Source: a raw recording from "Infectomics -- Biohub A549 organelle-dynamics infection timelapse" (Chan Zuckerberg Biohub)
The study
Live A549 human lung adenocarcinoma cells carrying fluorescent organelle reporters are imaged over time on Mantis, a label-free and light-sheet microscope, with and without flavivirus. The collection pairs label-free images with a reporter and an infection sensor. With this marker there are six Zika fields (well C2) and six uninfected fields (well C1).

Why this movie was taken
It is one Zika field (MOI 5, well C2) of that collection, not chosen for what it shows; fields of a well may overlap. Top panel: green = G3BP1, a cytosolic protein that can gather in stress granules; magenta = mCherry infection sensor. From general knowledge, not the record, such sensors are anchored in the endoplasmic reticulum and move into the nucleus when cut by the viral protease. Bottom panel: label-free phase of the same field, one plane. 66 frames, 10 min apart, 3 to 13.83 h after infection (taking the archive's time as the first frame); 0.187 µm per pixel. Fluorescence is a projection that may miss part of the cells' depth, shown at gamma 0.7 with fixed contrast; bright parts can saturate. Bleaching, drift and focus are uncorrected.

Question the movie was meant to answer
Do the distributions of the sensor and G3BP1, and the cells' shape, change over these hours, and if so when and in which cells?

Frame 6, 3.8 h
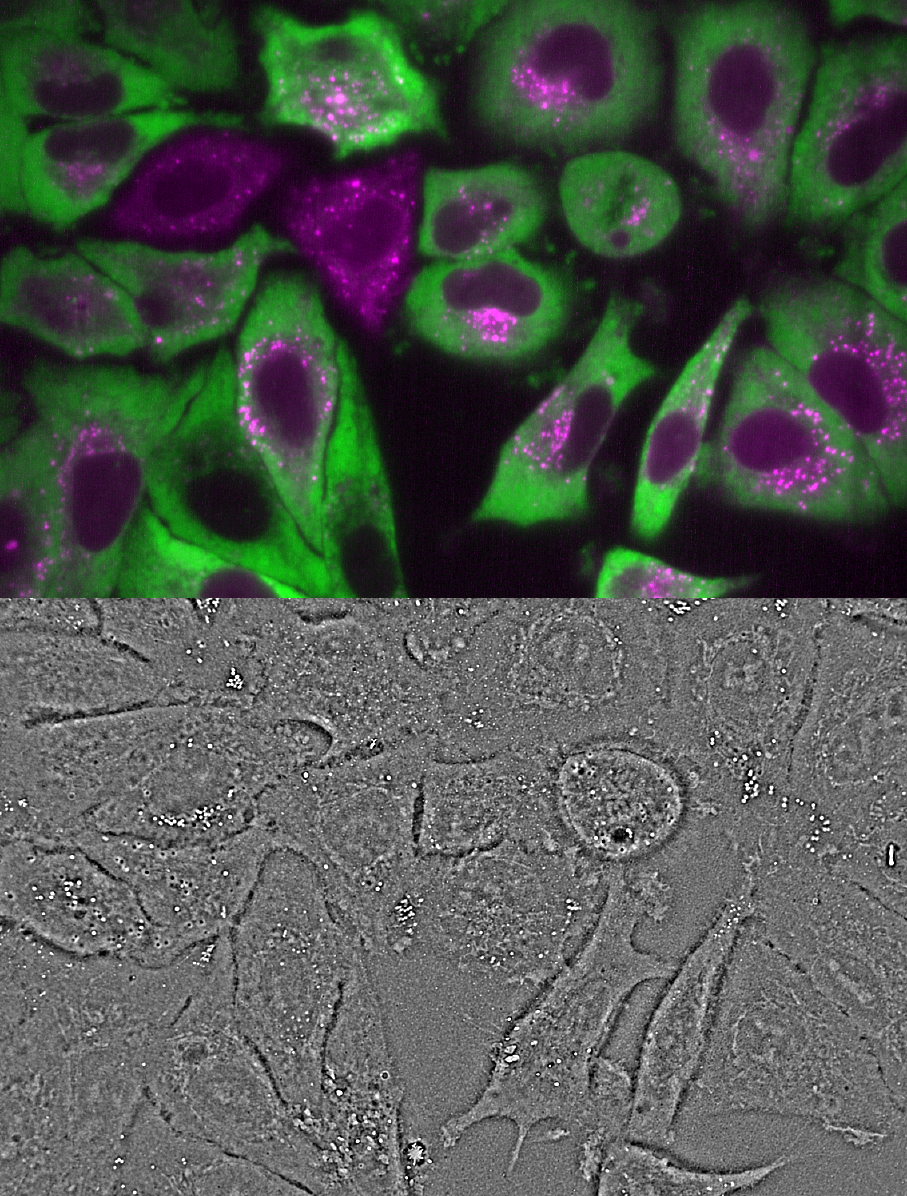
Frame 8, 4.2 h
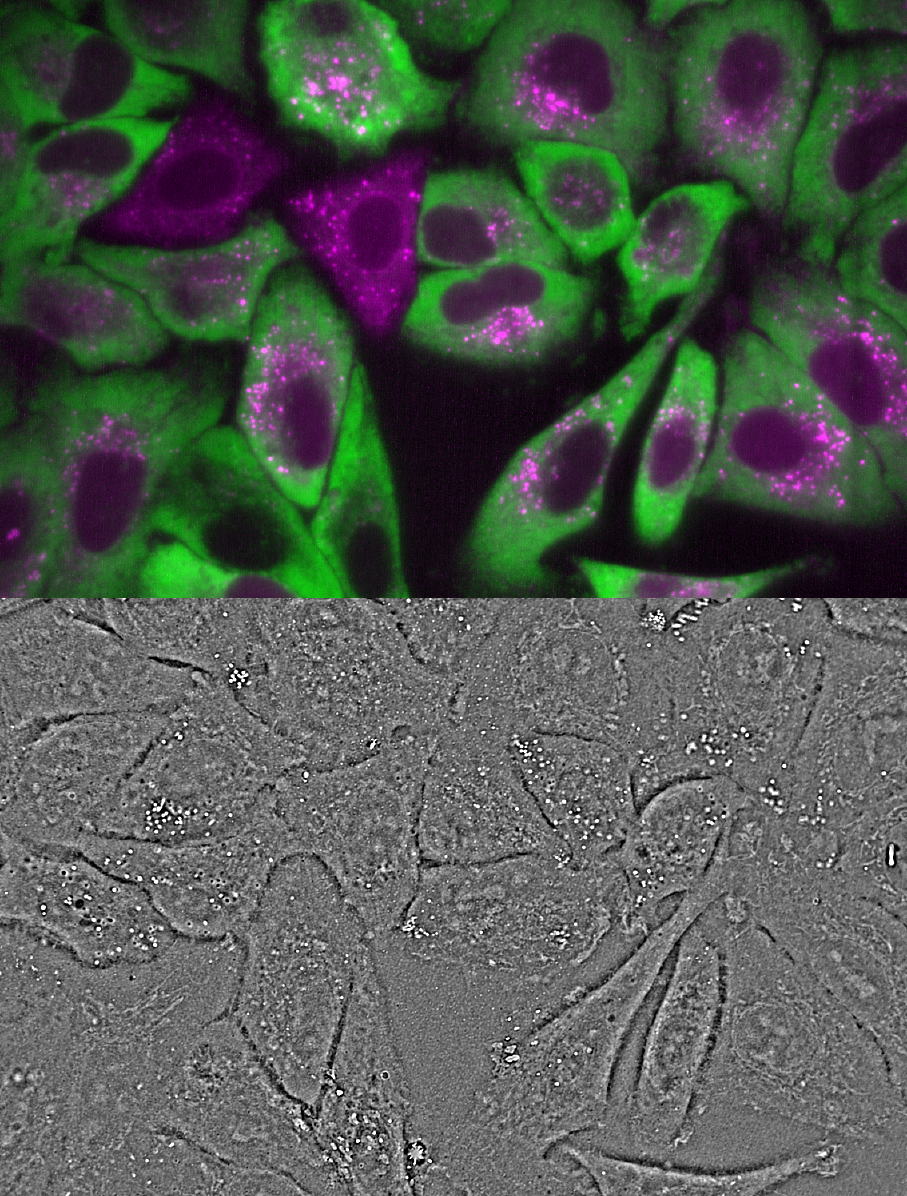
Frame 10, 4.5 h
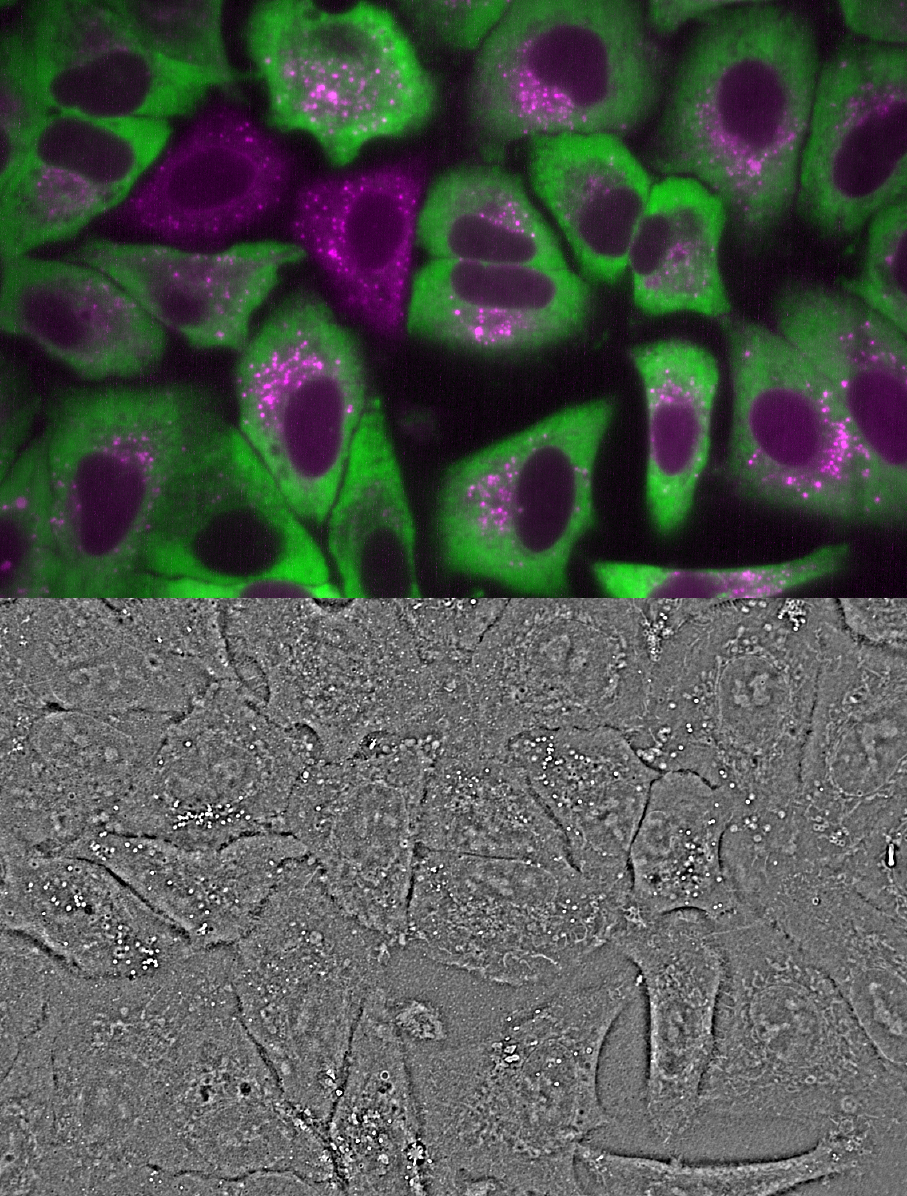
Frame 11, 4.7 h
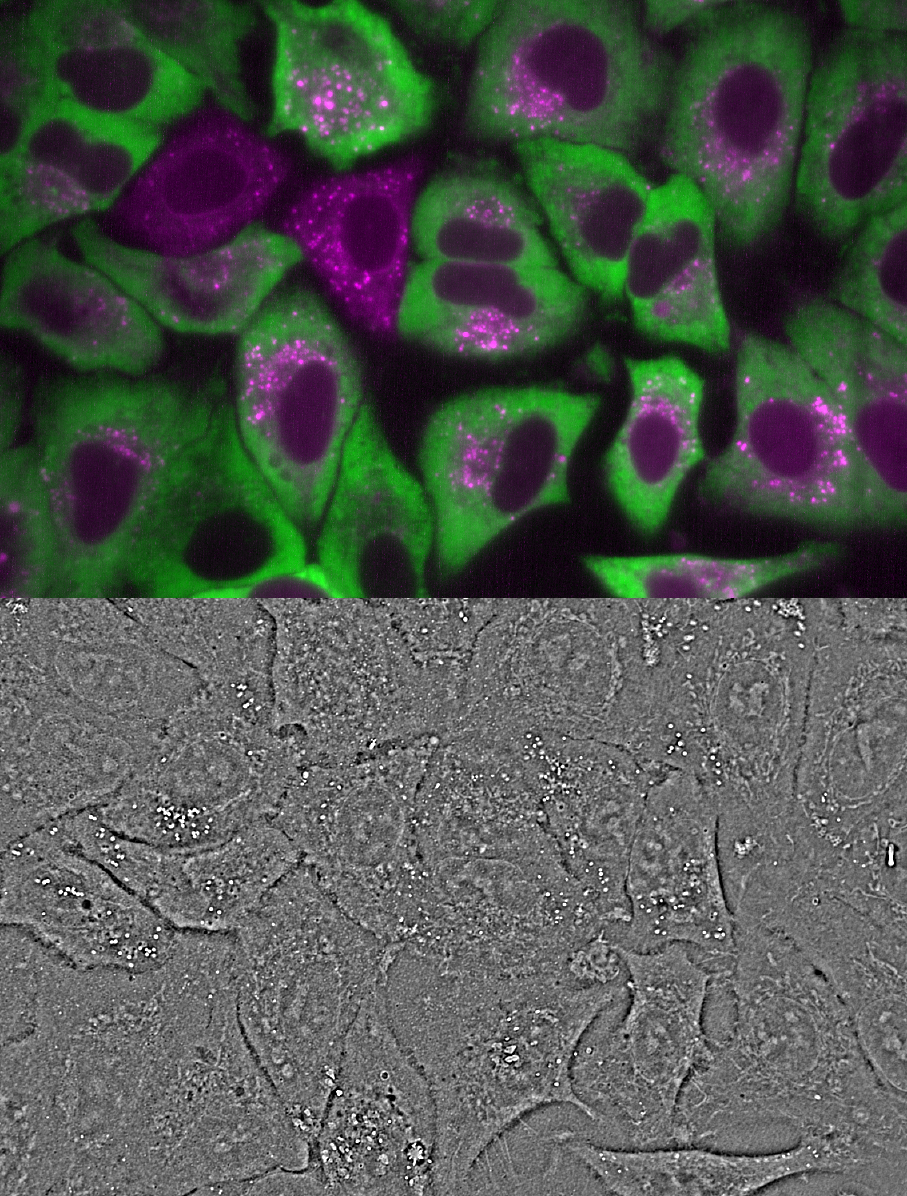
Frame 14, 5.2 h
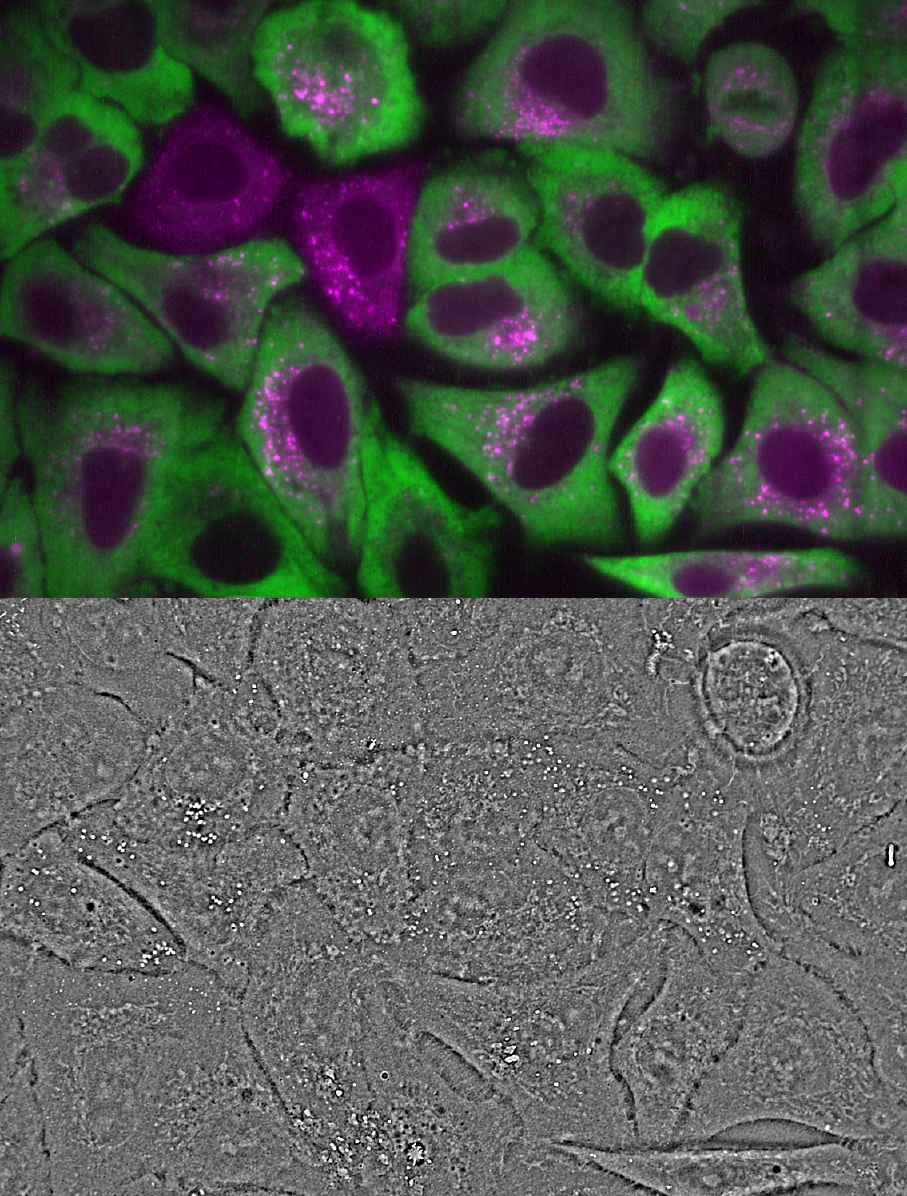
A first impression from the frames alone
Two sisters both load nuclear sensor, but hours apart and with different fates. Frames: the triangular upper cell appears to be the sister of the tall cell, both born at about 4.0 h. The tall daughter's nucleus rises from about 7.0 h without dividing and the cell collapses at 9.7 h. Its sister stays nearly flat until then, brightens from about 9.8 to 13.8 h, and is still alive at the end. The adjacent older pair stays dim. Inference: the mother may have passed on unequal amounts of viral RNA or replication sites, so one daughter reached the same state later. The sister's rise around the neighbour's death could instead be local transmission, or independent infection.

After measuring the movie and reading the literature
Sister cells show Zika sensor signal hours apart
In one pair of lung cells born from a single division in a Zika-infected culture, both cells moved the infection sensor into their nuclei, but one started roughly two hours before the other and collapsed, while the later one was still alive when filming ended; why they differed was not tested.

First, what could not be tested. No channel shows viral RNA, and two attempts to measure how the mother's contents were divided failed. Unequal inheritance, the first reader's explanation, is therefore untested.

What is seen concerns one pair in one movie. A bright cell rounds up at 3.8 h and two small cells lie in its place at 4.0 h, each followed onwards. They are sisters. Both then move the mCherry sensor into the nucleus. The tall right-hand daughter rises 4.7-fold and collapses into blebs between 9.5 and 9.67 h. The other rises 5.5-fold and is still attached at 13.8 h. The older adjacent pair changes at most 1.6-fold in the same frames, so projection, gamma or exposure drift do not readily explain the two rises.

The lag is less firm. It is 2.3 to 3.0 h at fixed levels, 1.8 h by each cell's own baseline, and 1.5 to 1.8 h relative to the older pair. Raw, uncorrected traces give only 0.7 h. Roughly two hours is a fair summary.

The later sister was already rising before her neighbour died. Under the baseline-departure rules she leaves baseline at frame 30 to 40, with the collapse at frame 41. The strictest version leaves a single frame, but a published Zika sensor in this cell line needs 8 h or more, so infection by that burst is ruled out in practice.

Is staggering usual? I scored 26 pairs in five infected fields, some of whose divisions were not well seen. At level 0.18, 15 loaded in both cells, three in one and eight in neither. Pairs such as A3, C1 and D2 rise almost together. Where both onsets could be timed, lags above 2 h were 2 of 6 at that level, 1 of 8 at a higher level and 0 of 9 by own baseline, where this pair is the largest. No other pair is a clean repeat. Sisters looked more alike than shuffled partners at some thresholds (p = 0.005) but not at others; on re-testing p ran from 0.01 to 0.56. I do not claim that sisters agree, nor that this pair breaks a rule.

Non-sister cells in a field typically differ by one to one and a half hours, with an upper quartile of 3.3 h in one comparison. Ordinary variation in infected cells is enough. One cell died and one lived, which tells nothing about mechanism.

No paper accompanies the archive. The nearest paper opened, PMC5850402, times sensor entry and death in single A549 cells without, in the passages read, comparing sisters. What remains is one well-followed instance of known heterogeneity.

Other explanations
1. Unequal inheritance of viral RNA or replication sites at mitosis (first reader's idea). About 20%. For: the cells were born at 4 h, after inoculation. Against: nothing here measures viral RNA; nuclear sensor was similar soon after birth (0.074, 0.077), though that is sensor, not virus; both attempts to measure how contents were divided failed. Not excluded, not supported.
2. Transmission from the dying sister to L. About 2%. L's rise precedes the collapse under all onset rules tried, though by only one frame in the strictest; a published Zika sensor in A549 first translocates 8-9.5 h after infection (PMC5850402), so a round begun at 9.67 h could not show at 9.5-10 h.
3. Earlier release from R or another neighbour, or later independent entry. About 7%. R loads only 0.7-3 h before L, too short for a round from R; late entry of inoculum, or virus from other cells, is not excluded.
4. Measurement artefact (swap, focus, expression, neighbour light). About 1% for the two rises; the size of the lag is much less certain.
Fate: R collapsed about 2 h after its fold-onset, L survived at least 4.3 h after its own. One cell each; no mechanism can be read from it.

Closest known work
Nearest: PMC5850402 (opened in passages). Zika protease sensor in live A549 cells, MOI 10, 10 min frames; translocation first at 8-9.5 h, about 80% of translocated cells dead by 40 h after translocation, mock negative. Same logic, cell line and virus, with single-cell translocation-to-death timing; no sister or daughter comparison in the passages seen. What is left as new is one sister pair followed from division to staggered sensor entry: an instance, not a rule.
PMC9640912 (opened in passages): dengue sensor in U2OS, translocation from about 8 h; no sister analysis in the passages seen.
PMC5676043 (opened in passages): HSV-1 single-cell tracking; cell-cycle position predicts expression, and 70% of cells that divided had a lower slope afterwards. DNA virus; no sister-to-sister lag in the passages seen.
PMC8100109 (opened): single-cell poliovirus kinetics; 'sister', 'daughter' and 'division' gave no match.
PMC6146703 (abstract only): adenovirus genomes on mitotic chromatin, equal distribution to daughters.
PMC5671993 (abstract only): HSV-1 onset can vary by more than 3 h between cells.

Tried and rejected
- Local transmission at the sister's death: rejected on timing.
- Division of cell contents at birth: first attempt merged the cells, second was misplaced; no partition number is claimed.
- Sister concordance as a finding: significant at some thresholds, not at others; dropped as a claim. Excluding A2, B7, C4 and B2 did not settle it (p 0.01 to 0.56).
- Distance-matched neighbours (<200 px): median 0.3 to 3.7 h from 1 to 4 comparisons; too few.
- Fold rule: gave a spurious onset in M11, whose nuclei carry almost no sensor, and misses pairs bright at the start.
- Nuclear-to-cytoplasm ratio: too noisy from ring contamination.
- Pairs M3, M9, M10, C3 and post-loss parts of other tracks dropped after overlay inspection.
- My first version said all but one division was seen; that was too strong and is corrected.

